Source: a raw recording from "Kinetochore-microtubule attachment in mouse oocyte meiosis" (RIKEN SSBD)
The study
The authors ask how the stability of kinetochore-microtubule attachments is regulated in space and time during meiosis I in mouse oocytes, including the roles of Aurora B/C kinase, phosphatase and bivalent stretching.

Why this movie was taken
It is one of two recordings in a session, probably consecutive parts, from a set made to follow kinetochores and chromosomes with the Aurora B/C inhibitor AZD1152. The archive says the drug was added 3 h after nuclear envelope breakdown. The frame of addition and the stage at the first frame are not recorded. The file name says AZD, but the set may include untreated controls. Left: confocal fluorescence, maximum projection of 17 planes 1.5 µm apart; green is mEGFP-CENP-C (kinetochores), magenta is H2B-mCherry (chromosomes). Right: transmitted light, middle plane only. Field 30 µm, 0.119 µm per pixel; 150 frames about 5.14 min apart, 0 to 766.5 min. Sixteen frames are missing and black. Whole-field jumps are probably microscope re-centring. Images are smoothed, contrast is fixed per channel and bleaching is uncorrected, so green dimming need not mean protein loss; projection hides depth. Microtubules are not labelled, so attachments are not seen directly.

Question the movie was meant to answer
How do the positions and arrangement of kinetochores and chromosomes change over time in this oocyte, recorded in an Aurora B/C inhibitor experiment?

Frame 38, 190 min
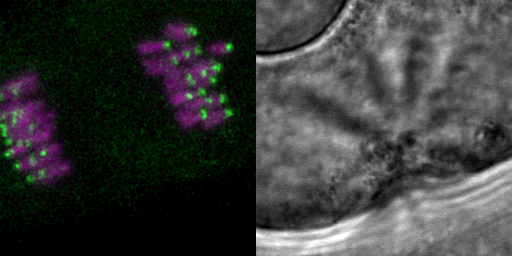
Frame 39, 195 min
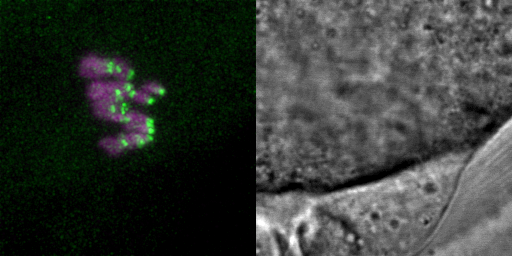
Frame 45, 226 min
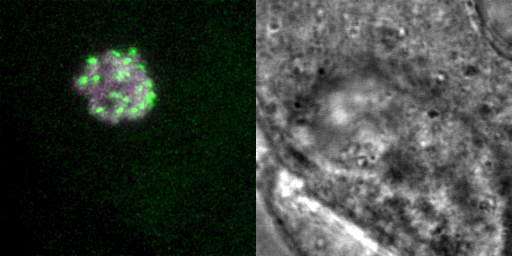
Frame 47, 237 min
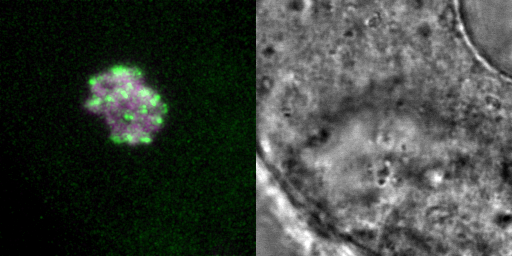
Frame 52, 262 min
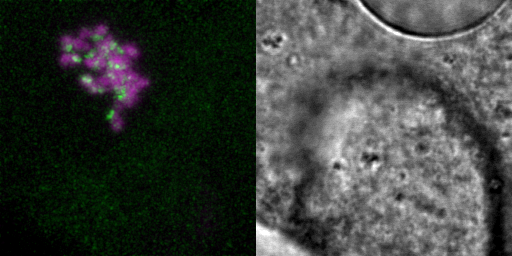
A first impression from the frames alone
CENP-C transiently coats chromatin between meiosis I and II, then clears as dyads re-individualise. Seen: a CENP-C haze over the arms appears at 195 min, is strong at 216-237 min while foci also look larger and brighter, and is mostly gone by 257-262 min. H2B changes much less, and cytoplasmic background stays flat. The pulse occupies the window when Cdk1 should be low (established). Inference: CENP-C binding to non-centromeric chromatin may be restrained by Cdk1 or Aurora activity and briefly permitted at meiosis I exit. Over-expression, depth and chromatin compaction are alternatives; bleaching cannot explain the rise.

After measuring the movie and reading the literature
Tagged CENP-C briefly coats whole chromosomes between divisions
In one living mouse egg cell, a tagged protein that normally marks only the centromeres spread over the whole chromosomes for about an hour as the first division ended and then left, and three other egg cells show a weaker coating around the time the nucleus breaks down.

What is missing comes first. The pulse at meiosis I exit is seen in 1 of 1 oocyte, in an uncertain drug state; no other listed movie reaches anaphase. The polar-body chromosomes, the only internal replicate, are at the field edge and out of focus, and did not show an equal coat (0.36 and about 0, against 0.8-0.95). Kinase activity, endogenous CENP-C and mEGFP alone were not tested.

What is seen is robust. CENP-C should appear as foci on otherwise dark chromosomes, and does through metaphase I. As homologs separate, green spreads over the chromosome mass, then leaves as dyads become distinct. Away from foci, green/H2B goes from 0.11 to 0.49 at 195 min, 0.95 from 211 to 242 min, 0.47 at 252 min and 0.25 by about 270 min, with a tail to about 350 min. H2B per pixel rises only 1.25-fold and stays up after the haze falls; background is flat; bleaching can only lower the signal. Allowing foci to blur at four widths, an H2B-shaped term still rises from near 0 to 0.5-0.8, so part of the raw 0.95 is blur. Clipping makes the peak a lower limit. A gain at centromeres is not shown.

Could the projection have made it? A maximum projection keeps the brightest plane and does not add up overlapping chromatin, and H2B is projected alike, so a 9-fold ratio change is unlikely to come from it. It can, however, mix in foci from other planes and hide weak green under noise. That bias is worse in the germinal vesicle and the polar body.

The three earlier recordings add a partial test. Around nuclear envelope breakdown, 3 of 3 oocytes gain an H2B-shaped green coat (0.02-0.06 to 0.21-0.47) that fades over about 1-1.5 h. With foci included, the rise is 4-fold from the dip just before breakdown but only about 2-fold from the germinal-vesicle level.

Restraint by M-phase phosphorylation fits both times, but is inference. The germinal vesicle, with low Cdk1 and little coat, requires limited access as well. Aurora loss, drug, a transient membrane and excess tagged protein remain open. Claims are confined to this tagged protein in these four oocytes.

The source abstract does not mention the coat and the paper could not be read. The nearest opened paper is PMC10156168, with persistent CENP-C on worm oocyte chromosomes. A transient coat in mouse oocytes was not found in ten searches of open papers. Deciding tests: staining of endogenous CENP-C at telophase I and after breakdown, mEGFP alone, untreated oocytes at MI exit with both sets in focus, and acute Cdk1 inhibition.

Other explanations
These overlap and do not sum to 1.
1) Excess tagged protein with weak affinity for chromatin. Explains visibility, not timing; 0.6 as a necessary condition. No expression-level or mEGFP-alone test.
2) Compaction or depth as main cause. At MI exit H2B per pixel rises only about 1.25x and stays at 0.31-0.38 in frames 50-56 while arm green falls to 0.08; 0.05. At breakdown H2B rises 2-3x overall, so compaction adds more there.
3) Blur from crowded foci. Contributes to the raw ratio, but a chromatin term is needed. Outside chromatin, 5-9 px from foci, haze is 0.04-0.09 against about 0.35 on arms. Out-of-plane foci in the projection are not excluded; 0.07 as main cause.
4) Saturation or scaling: clipping can only lower the peak; 0.01.
5) Transient membrane and import of soluble CENP-C. Green follows the H2B edge, but the mass is a compact ball at 216-237 min and one transmitted-light plane cannot exclude a membrane; 0.15.
6) AZD1152 as a contributor: no identified control reaches anaphase; 0.2.
7) Aurora leaving chromosomes rather than Cdk1; 0.25.

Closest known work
- Nearest opened: PMC10156168 (passages). C. elegans CENP-C (HCP-4) is on meiotic chromosomes throughout meiosis I and recruits PLK-1 to arms. Same: CENP-C on oocyte chromosome arms. Differs: holocentric worm, persistent. Left as new: a transient whole-chromatin coat of tagged CENP-C in a mouse oocyte at MI exit, and around breakdown.
- PMC10721191 (opened, passages): Drosophila oocytes; over-expressed CID spreads over chromatin and recruits CENP-C. Differs: CENP-A-driven, not timed to MI exit.
- PMC13021935 (opened, passages): Xenopus M18BP1, with a CENP-C motif, binds CENP-A nucleosomes in interphase and not metaphase. Same logic, different protein. It cites Watanabe 2019 (CDK1 phosphorylation of CENP-C; PMC6891089, not in the collection), known here by title only.
- PMC4236741 (opened, passages): CENP-C binds CENP-A/H3.3 nucleosomes; ectopic in CENP-A over-expressing cells. No timing.
- PMC5957430 (opened, passages): Drosophila spermatocytes with tdTomato-Cenp-C; no arm coat in the passages seen.
- PMC3093364 (not opened, opening only): Drosophila CENP-C assembly timing in mitosis.
- PMC3763809 and PMC7917552: not in the collection.

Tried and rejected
Measurements against or neutral:
- Polar-body set. Frame 38: both sets similar (0.48 for the edge set; 0.475 for the whole field). Frame 43: 0.36 +/- 0.06. Frame 49: dG -0.001 +/- 0.002, where an equal coat predicts about +0.03. Frames 46 and 52 negative, frame 47 0.36 within noise. Frames 57-59: 0.27-0.32. Either a weaker coat there, or faint signal lost under the noise of a maximum projection; undecided.
- Whole-chromatin green/H2B (foci included) is 0.23-0.29 in the germinal vesicle, dips to 0.13-0.14 just before breakdown, then peaks at 0.51, 0.57, 0.64 (L5, L15, L6). The rise is about 4x from the dip but only about 2x from the germinal-vesicle level, and the end level (0.19-0.25) is no lower than that level.
- Cytoplasmic drawdown at breakdown: L5 falls 0.020 -> 0.009 but starts before the coat; L15 0.019 -> 0.016; L6 0.022 -> 0.019-0.020. Not a repeatable result, so dropped as support. MI exit: 0.033-0.037, no dip.
- Gain of CENP-C at foci: not shown.
- No second pulse later in the main movie.
- The a check and a check printouts were cut at their ends; only printed rows are used.
- Other oocytes at MI exit: not in the list.

